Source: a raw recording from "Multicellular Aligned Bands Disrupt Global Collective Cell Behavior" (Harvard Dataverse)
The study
The authors confine primary pig aortic valve interstitial cells to microcontact-printed circular collagen islands, nominally 400 µm across, on polyacrylamide gels of about 20 kPa, and study collective cell behaviour there. The deposit's three experiments are untreated islands imaged about daily, time-lapses, and islands imaged daily with calcium depleted by EDTA.

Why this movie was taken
It is one of several time-lapses following individual untreated islands more closely than daily imaging allows. No stimulus is recorded. Cell type is inferred from the paper, as the files are unlabelled. Grey is phase contrast; red is the authors' overlay, inferred to be propidium iodide (dead-cell nuclei), reportedly applied at the start. Red brightness is uncalibrated and changes across the whole experiment, so fading does not show recovery or clearance. There are 50 frames, inferred to be 30 min apart (about 24.5 h in all), at roughly 1 µm per pixel; no clock or scale is printed. Culture age at the start is unknown. The crop follows the island; black margins lie outside the camera field and may hide part of it. Grey is divided by each frame's median; abrupt whole-frame focus or shading changes are artefacts.

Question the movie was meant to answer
Over about a day, do the shape, orientation, arrangement and movement of cells on a confined island change, and where are any red-marked cells?

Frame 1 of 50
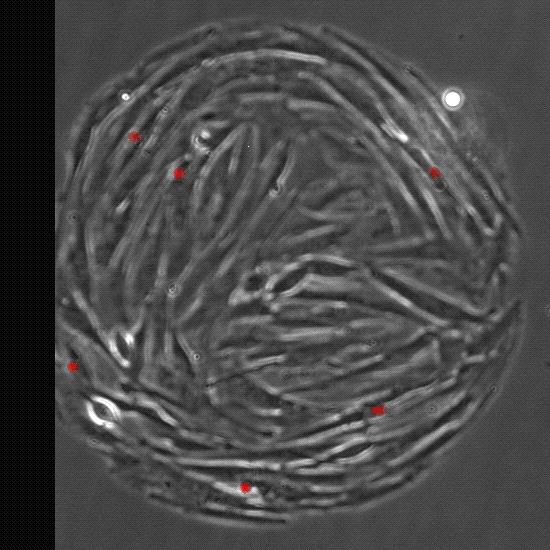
Valve interstitial cells are the fibroblast-like cells that maintain the collagen-rich matrix of the aortic valve. When activated, they resemble myofibroblasts, pulling on matrix through actomyosin and focal adhesions and on neighbours through cell-cell junctions. Here they can adhere only to a collagen disc on a compliant gel, so crowding, contact guidance between neighbours and the non-adhesive border together should shape their order. In other spindle-cell layers, elongated cells align locally like a nematic, and a circular border forces mismatches where domains meet. The movie asks whether this arrangement holds or reorganises over a day without added stimulus, and where dead cells lie.

The island is already nearly confluent and strongly ordered. Long, thin cells wrap the rim in concentric arcs, whereas the interior holds separate domains: oblique cells in the upper left meet a more transverse group in the lower centre and right. Their junction near the centre contains bent cells and small dark openings, probably local gaps or thin regions. A few phase-bright, rounded or lens-shaped cells, notably at the lower-left periphery, could be dividing, retracting or loosening; one frame cannot distinguish these. Six presumed propidium iodide-positive sites are scattered, mostly toward the periphery, with no central cluster, suggesting sparse death within a largely intact layer.

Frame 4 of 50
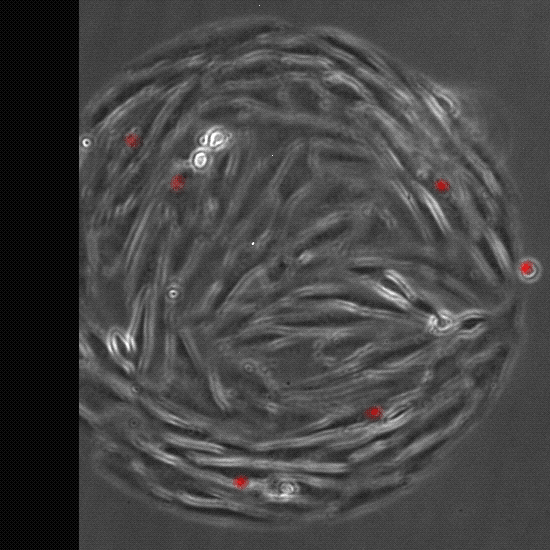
The layer keeps its overall order while individual cells round up, probably to divide, then flatten back into line. The lens-shaped cell at the lower-left rim flattens within about an hour into slender processes running along its neighbours' arcs, which favours division or transient retraction over lasting detachment. Near the centre, a swollen cell gives way to two phase-bright bodies end to end, then both flatten. Toward the right-hand convergence, a fully rounded cell becomes two adjoining bodies within one 30-minute step, and in the upper-left interior another round cell becomes a bright pair in the same step. These two sequences look most like division, though no chromosomes are visible, and blebbing remains possible for the upper-left pair. Rounding lowers adhesion only briefly; neighbours probably guide respreading.

The persistent central gap has nearly closed by the last step, presumably as bordering cells spread. Five original propidium iodide sites stay nearly in place; the sixth, at the left rim, is covered by the advancing field edge. The new one marks a round body just outside the rim, probably a drifting dead cell, so it shows no new death within the layer.

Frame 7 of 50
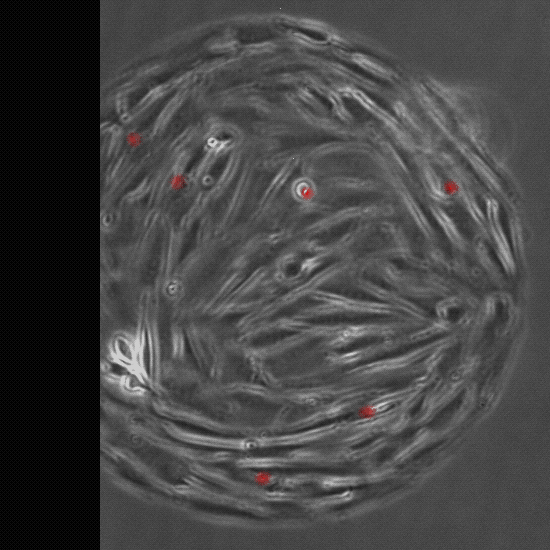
The layer keeps its domains, but tension and crowding are probably loosening it where they meet. At the lower left, where interior cells run into the rim arcs, a lens-shaped cell grows brighter over the first hour. In the last step the junction then becomes a thick, bright cluster with a second body beside it, so cells are rounding, retracting or piling up there; division is also possible. The central gap reopens with bright borders, so the closure I noted was transient. Dark openings also appear at the right-hand convergence after its paired bodies flatten.

The paired upper-left bodies are replaced by elongated, propidium iodide-negative cells, favouring respreading daughters over death. A marked round body appears abruptly over the upper interior, probably a floating dead cell that settled, possibly the one earlier outside the rim. The lowest marked site moves steadily about 20 µm along its arc while the other lower site shifts slightly the opposite way. Dead cells cannot crawl, so neighbouring streams probably carry them, with no sign of whole-island rotation.

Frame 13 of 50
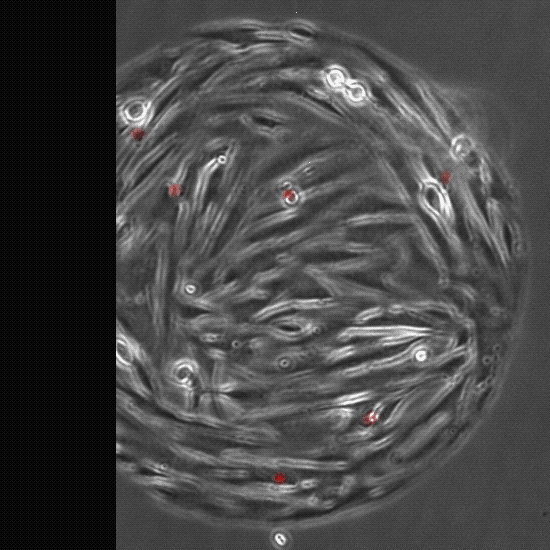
The layer is dividing in many places, both at the rim and in the interior. In the lower interior, one cell rounds fully, becomes a touching pair 30 minutes later, then largely respreads within the next hour. A spindle nearer the lower-left junction follows the same path, and by the end one presumed daughter is spreading thin processes while the other stays rounded. Such speed fits mitosis: cells loosen focal adhesions, stiffen their cortex, divide and re-adhere. In the lower-left cluster, one body also becomes a pair and flattens, so division explains that part better than the loosening I proposed; the oval cell beside it persists.

The domains survive this turnover, probably because neighbours guide respreading. The central gap closes. No rounding cell gains propidium iodide signal, weak evidence against death because the dye was given early. The lowest marked site advances about 15 µm further along its arc in the first hour and then stalls, while the lower-right site slides about 17 µm one way and returns, and the upper-interior body wavers by a similar distance. The carriage is therefore uneven and reversible, although crop drift limits precision.

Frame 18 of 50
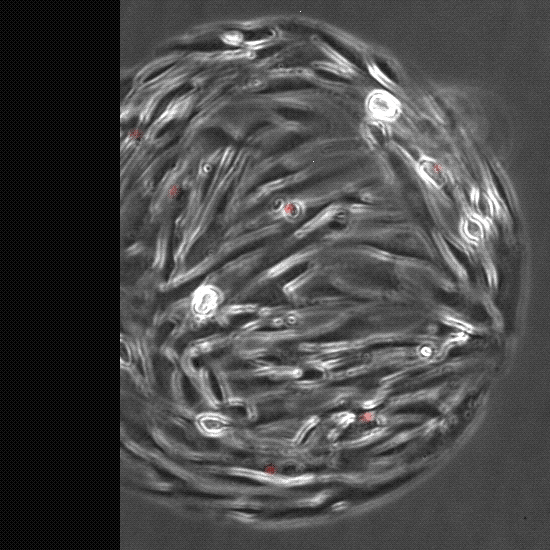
Division continues throughout the island and now appears to perturb alignment locally. In the lower-left interior, a fully round cell becomes a pair within 30 minutes and flattens by the next step; a round cell at the right-hand convergence follows the same course. Pairs also appear and respread in the upper interior and lower centre. Several pairs lie across their neighbours' long axes, perhaps because rounding weakens the shape cues that orient spindles in other elongated cells, or because daughters rotate afterward.

Respreading is therefore less strictly guided than I suggested: short, steep or bent cells, probably including daughters, now occupy the lower-left junction beside transverse neighbours. The broad domains and rim arcs nevertheless persist, while the right-hand convergence sharpens nearer the rim.

Beside the lower-right propidium iodide site, a bright cluster breaks into irregular small bodies, suggesting blebbing or death, although dividing daughters beside old debris remain possible. Six marked sites persist; none is clearly new.

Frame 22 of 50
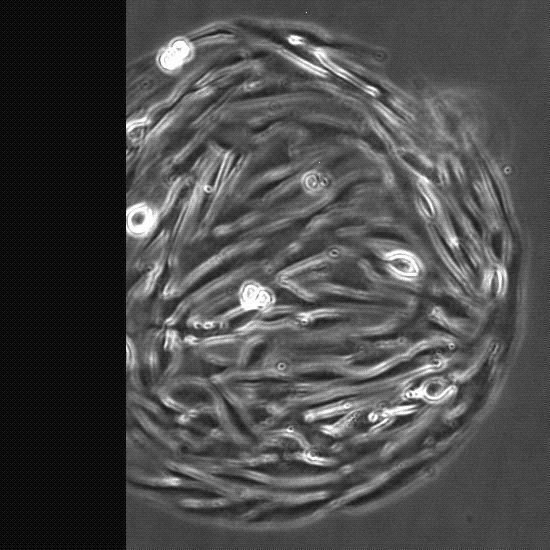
The layer keeps dividing without losing its large-scale order. At the upper-right rim a round cell becomes a touching pair in 30 minutes and flattens by the next step, after which the cells there lie in long files parallel to the border. The lower-left lens-shaped cell also forms a pair; one compact bright body remains as the other presumably spreads, and it too flattens. New pairs end the interval at the upper-left rim, after clear rounding, and near the centre, where rounding probably fell between frames.

In the interior, domain boundaries persist: steep and transverse cells still meet at the lower-left junction, and the central chevron remains, so turnover has not erased these mismatches.

Propidium iodide signal disappears at every site, yet the upper-interior marked body persists in phase, so this is signal loss, not clearance. Near the lower-right site, short elongated cells now lie among small round bodies, making surviving cells beside debris more plausible than wholesale death.

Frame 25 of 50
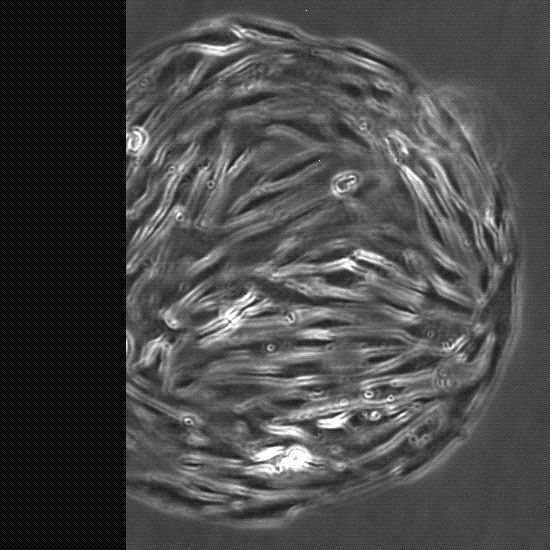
The layer keeps dividing, and the transverse domain is becoming more uniform. The left-margin round cell becomes a bright cluster, then elongated cells. A pair beside the central chevron appears in one step; within the next hour its presumed daughters spread end to end along neighbouring cells, here consistent with guided respreading. A round cell with a thin process, left of centre, gives way to narrow cells crossing at an angle, so local misalignment still arises. At the lower margin, a newly rounded cell becomes a granular body beside bright elongated ones; division, blebbing or pile-up all remain possible.

Steep cells in the lower interior give way to transverse neighbours, while the chevron and steep cells farther left persist. Neighbour alignment is therefore probably smoothing short-range disorder without removing the main mismatches. The upper-interior body, formerly propidium iodide-marked, moves about 30 µm rightward in an hour and then stalls, suggesting passive carriage or sliding over the layer. No marker signal is visible, which leaves current death unresolved.

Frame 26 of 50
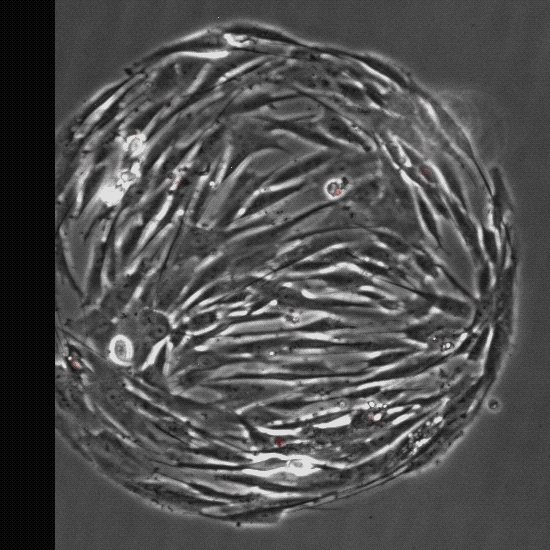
The layer keeps its large-scale order, and the newly exposed left side shows what the transverse cells run toward. Steep upper-left files, transverse cells and lower rim arcs meet beside several broad, flat, polygonal cells. Competing alignments probably leave these cells without one guiding direction, so the lower-left junction looks like a counterpart to the right-hand convergence. A rounded cell stands where the field edge had cut across the persistent oval cell, so it is probably the same one, still unspread. Sharper focus and a wider field explain most of the apparent change, so these features need not be new.

At the lower margin, the granular body gives way to a bright, lens-shaped cell among long spindles. It lacks propidium iodide signal, which favours respreading over fragmentation.

Propidium iodide signal returns faintly at seven sites, which supports signal loss rather than clearance. All seven were marked before: the six present at the start, including the left-rim site that had left the field, plus the body that settled on the upper interior. The mark beside an irregular bright cluster in the upper left is one of the original six, so it does not show that those cells are newly dying.

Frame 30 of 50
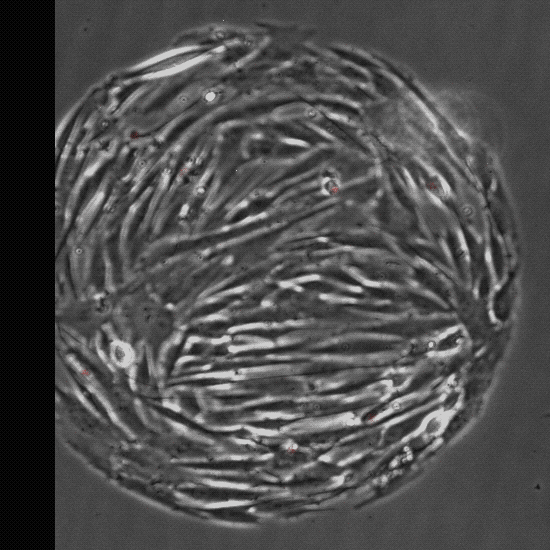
The layer is still dividing while its architecture holds. In the upper interior, a cell rounds between domains, becomes an elongated double-looking body and flattens over about 90 minutes. At the top of the transverse domain, a pair appears within one step and spreads end to end along its neighbours. Near the right-hand convergence, a swollen cell becomes an irregular pair, then elongated cells. Guided respreading explains how this turnover leaves both junctions and the rim arcs intact.

The upper-left cluster mostly flattens within 30 minutes beside its old propidium iodide mark, so its cells were probably living and dividing past debris. A lower bright cluster beside a marked site also flattens without gaining signal. The rounded cell among the left-hand polygonal cells does neither; if it is the oval cell seen earlier, it has stayed unspread for about 12 hours, far longer than its dividing neighbours, so it may be arrested in mitosis or poorly attached. The left-rim and lowest marked sites drift about 13 µm along their arcs while the lower-right one stays put, consistent with local streaming, not whole-island rotation.

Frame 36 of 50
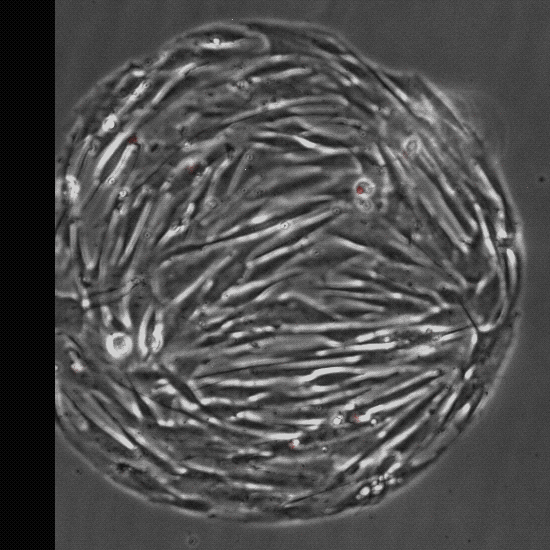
The layer keeps dividing at its border and at the mismatch between domains without losing either. At the upper-left rim, an elongated bright cell rounds and becomes a touching pair 30 minutes later; a compact bright body remains for another hour before the cells flatten into the border arcs. At the lower-left junction, a steep cell rounds beside the persistent round cell, then becomes two bodies side by side that begin spreading parallel to each other. They lie steeply, across the ends of the transverse files, so division here probably renews the mismatch rather than erasing it.

The persistent round cell has now probably stayed rounded for about 15 hours, partly out of view, while neighbours complete the sequence in one or two, favouring mitotic arrest or poor adhesion over normal division. It gains no propidium iodide signal.

No marked site is clearly new. The upper-right site, nearly stationary until now, slides about 40 µm inward from the rim. The upper-interior marked body moves about 25–30 µm rightward while the lower-right site shifts about 15 µm the other way, supporting uneven internal carriage over whole-island rotation.

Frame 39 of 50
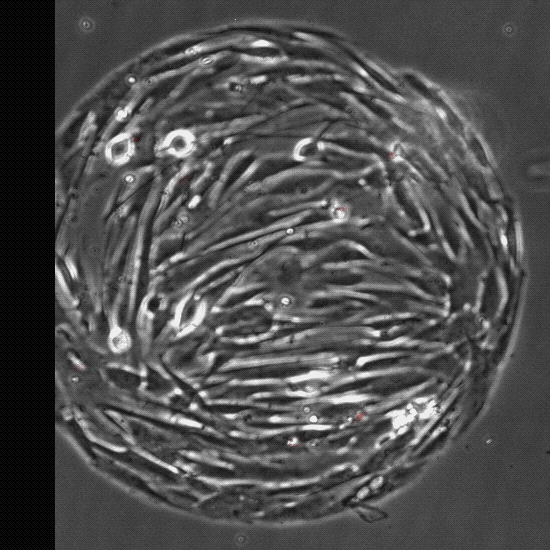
The layer enters a denser bout of rounding, probably mitotic, while its large-scale order holds. In the transverse domain, a spindle swells into a bright, possibly double body within 30 minutes, then flattens over the next hour into elongated cells along their neighbours. Near the lower-right arcs, a round cell becomes an irregular bright cluster in one step; division and blebbing both remain possible, though it gains no propidium iodide signal. In the upper left, a lens-shaped cell rounds over the interval and a second round cell appears beside it.

The lower-left daughters lengthen into steep files, retaining that mismatch. The persistent round cell narrows and shows a process, so poor attachment with attempted respreading now seems likelier than mitotic arrest. At the right-hand convergence, cells end bluntly around a broader flat area, probably where competing alignments leave thin cells.

A marked round body appears at the upper-left rim in one step and is gone in the next, probably a dead cell drifting past. The upper-interior marked body reverses, moving about 27 µm back while the lower-right site barely shifts, and the upper-right site creeps about 15 µm farther inward. This argues against steady whole-layer flow and favours fluctuating, local carriage.

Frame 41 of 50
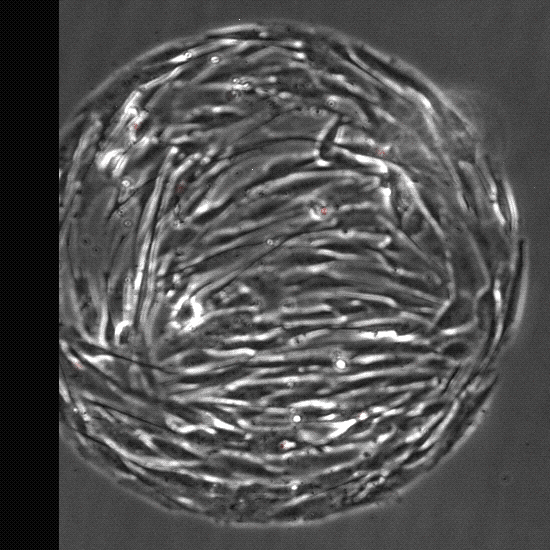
The upper-left rounding cells complete division-like sequences side by side. Both round cells become irregular pairs within 30 minutes, then flatten into elongated cells by the next step. The adjacent propidium iodide site shifts slightly and no new signal appears, so daughters respreading past older debris fits better than death. The bright lower-right cluster also flattens into spindles along the arcs, which now favours division over blebbing.

The persistent lower-left round cell finally loses its round outline and becomes a small, dimmer, hooked body among steep files. Delayed respreading is plausible after the process it showed earlier, but no spread cell can be traced from it, so shrinkage or loss is also possible. Nearby, a lens-shaped cell rounds fully, then becomes uneven and less bright without a clear pair, so its division is unconfirmed.

Transverse files still meet steep cells at the left and arcs at the right: turnover refills the mismatches without resolving them. The upper-interior marked body edges rightward and then drifts about 24 µm left, while the lower-right site barely moves.

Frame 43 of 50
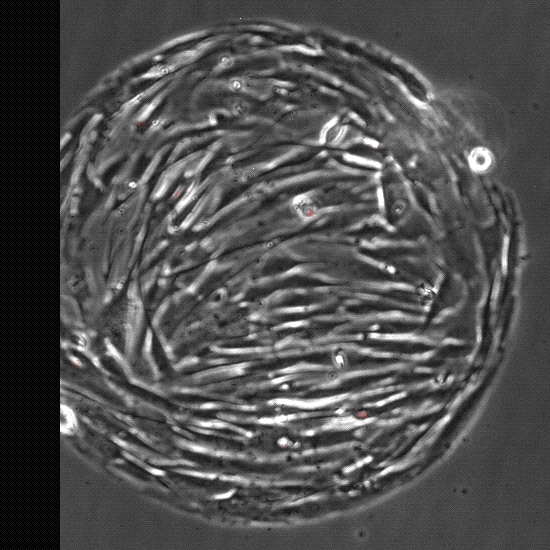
The lower-left mismatch is rebuilt with a new shape while the broad domains and rim arcs hold. The fully rounded cell there flattens within 30 minutes, and two elongated cells now form a V in its place. They could be its daughters, but no paired stage is visible. By the last step, the long steep files beside it give way to broader, bent cells angled between the transverse domain and lower arcs, probably because no single neighbour direction dominates. The formerly persistent round cell is no longer distinguishable there; respreading is likely but was not followed through, so detachment cannot be excluded.

The upper-left pairs have settled into parallel spindles, and the nearby propidium iodide sites remain small. Two bright round cells appear in the last step, at the upper-right and lower-left rims; mitotic rounding or settling from the medium both fit, and neither carries propidium iodide signal. The upper-interior marked body drifts about 13 µm farther left; the lower-right site stays put. No marked site is clearly new.

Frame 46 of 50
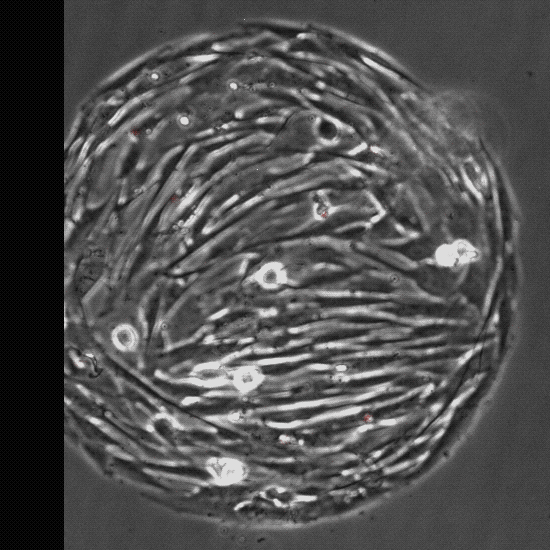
The layer enters another cluster of rounding, comparable to the one around 6.5–7.5 h, with its main domains still in place. At the right-hand convergence, a cell rounds and becomes a bright pair 30 minutes later. Along the lower rim arcs, a second pair replaces elongated cells within one step, while a neighbouring round cell gives way to short, bent bodies. Two transverse-domain cells round in the last step, keeping processes along their neighbours; in other cells, such retraction fibres guide daughters back over the mother's footprint (PMC7614879). With so few events and 30-minute sampling, chance clustering explains the timing as well as synchrony does.

The upper-right rim cell brightens, extends processes and flattens over 90 minutes without a clear pair, so it was living, but division or late attachment remain possible. At the lower-left junction, a lens-shaped cell rounds where the long-rounded cell had stood and stays round for at least 30 minutes; it could be that cell again or a neighbour.

None of these rounding cells gains propidium iodide signal. The upper-interior marked body reverses again, by roughly 20 µm, supporting fluctuating carriage.

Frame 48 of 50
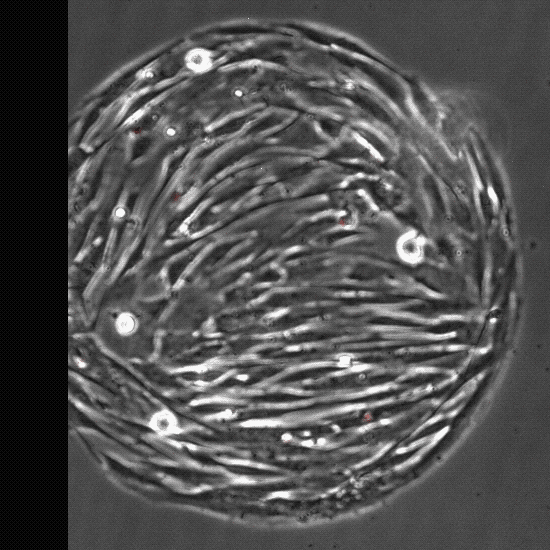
The latest cluster of rounding largely resolves into respread cells while new rounding begins elsewhere. Within 30 minutes, two neighbouring transverse-domain cells, one round and one swollen, give way to a touching pair and a separate body in line. All three then flatten among their neighbours, fitting at least one division and rapid guided respreading. The other round cell in that domain becomes small bent cells without a clear pair. The lower-rim pair flattens into its arcs within one step, as does the right-hand pair an hour on, where an adjacent elongated cell has probably rounded.

A rim cell at the upper left swells and then rounds; another rounds in the lower-left arcs, keeping tapered processes. The lower-left junction cell stays round throughout, so prolonged mitosis or poor attachment fits better than a quick division. It lacks propidium iodide signal.

Both mismatches persist. The upper-interior marked body moves about 20 µm rightward while other sites barely shift, again indicating local carriage. Small bright bodies near a faint lower mark could be debris or blebs.

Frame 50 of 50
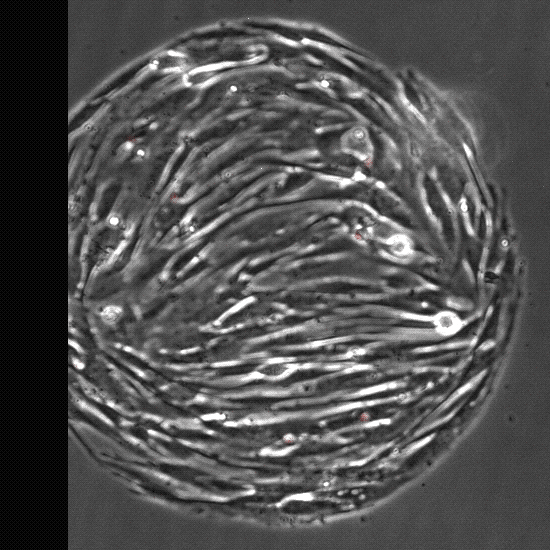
The layer ends the movie still dividing, with its architecture intact. At the upper-left rim the round cell becomes a touching pair in 30 minutes, then flattens into elongated cells along the border. In the lower-left arcs the round cell collapses to a crescent and then respreads among its neighbours without a clear pair. The rounded cell near the right-hand convergence instead stays round, shrinking and gaining a tapered end, while another rounds at the tip of the transverse files, keeping a long retraction process. The lower-left junction cell remains round but turns dimmer and granular; respreading or degeneration both fit, as it lacks propidium iodide signal.

A swollen, pale body appears in the upper-right interior beside a propidium iodide site. That mark is the original upper-right site, which has slid inward since the start, so it records old debris, not a new death; the pale body itself is unmarked and could be a spreading or a failing cell. The upper-interior marked body drifts about 20 µm while the lower sites barely move. Across the day, cells turn over and shift locally, but both mismatches and the rim arcs endure.

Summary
Valve interstitial cells line up with neighbours and with the island border, while division continually replaces cells in that pattern. At 0 h rim cells already wrapped the border. Inside, steep upper-left cells met transverse ones, with bent cells and gaps near the centre. Throughout the day cells rounded, often formed touching pairs within 30 minutes and flattened within one or two hours. Some respread in line, while others left short, angled cells, conspicuously around 8.5 h. Rounding came in clusters, around 7 h as well as 22–23 h, with no clear late peak.

The rim arcs stayed tangential, but the interior simplified. Interior alignment (0 random, 1 parallel) rose from about 0.4 in the first 4 h to 0.7 by 8.5–12 h and 0.8 in the last 4.5 h, as gently arched files came to span it and the central chevron largely disappeared. The left junction moved roughly 60 µm outward while the right one stayed near the rim. Neighbour alignment, probably helped by turnover, could smooth the interior while the circular border keeps mismatches near the rim.

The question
Partly answered. Shape changed mainly through brief rounding and respreading. Orientation stayed circumferential at the rim and became more uniform inside (frames 1, 25, 41, 50). Movement was local, without whole-island rotation: the lowest marked site ended about 65 µm along and inward from its start, the upper-right site slid about 65 µm inward, mostly between 15 and 21 h, and the lower-right site ended about 15 µm away. Marked sites stayed few and scattered. Those that lasted were the six present in frame 1 plus one body that settled on the upper interior by 2 h; brief marks on round bodies looked like passing debris. No lasting new death was marked, including beside frame 50's swollen body. However, the dye was given early and its signal vanished from 10 to 12 h, also in two other islands, so later deaths could be missed. Lost left-side coverage, the focus change at 12.5 h and crop drift also limit the answer.

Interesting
1. The opposing junctions behave as paired +1/2 defects: the cell axis turns by half a turn around each, and this pair persists while extra +1/2 and −1/2 pairs come and go. Other spindle-cell layers in discs likewise show only two +1/2 defects (PMC8767198). Confidence in the pairing here is fairly high. Mapping many islands, including elliptical ones, would test whether the border sets their positions.

2. Cells may respread slowly at mismatches. One left-junction cell probably stayed rounded from about 2.5 to 19 h, partly out of view, and a cell at the same place stayed rounded for at least two hours near the end, whereas most took one or two. This could mean poor adhesion, weak guidance or mitotic arrest. Confidence is low, because these may even be one cell; live histone and actin reporters could compare mitotic and respreading times by location.

3. The upper-interior marked body repeatedly reversed, by about 10–30 µm at a time, while lower sites barely moved late on. Fluctuating cell traction could carry it, or it could slide loosely over the layer. I am confident of the reversals, not the cause. Tracking live nuclei beside inert surface beads, with and without myosin inhibition, would separate these.

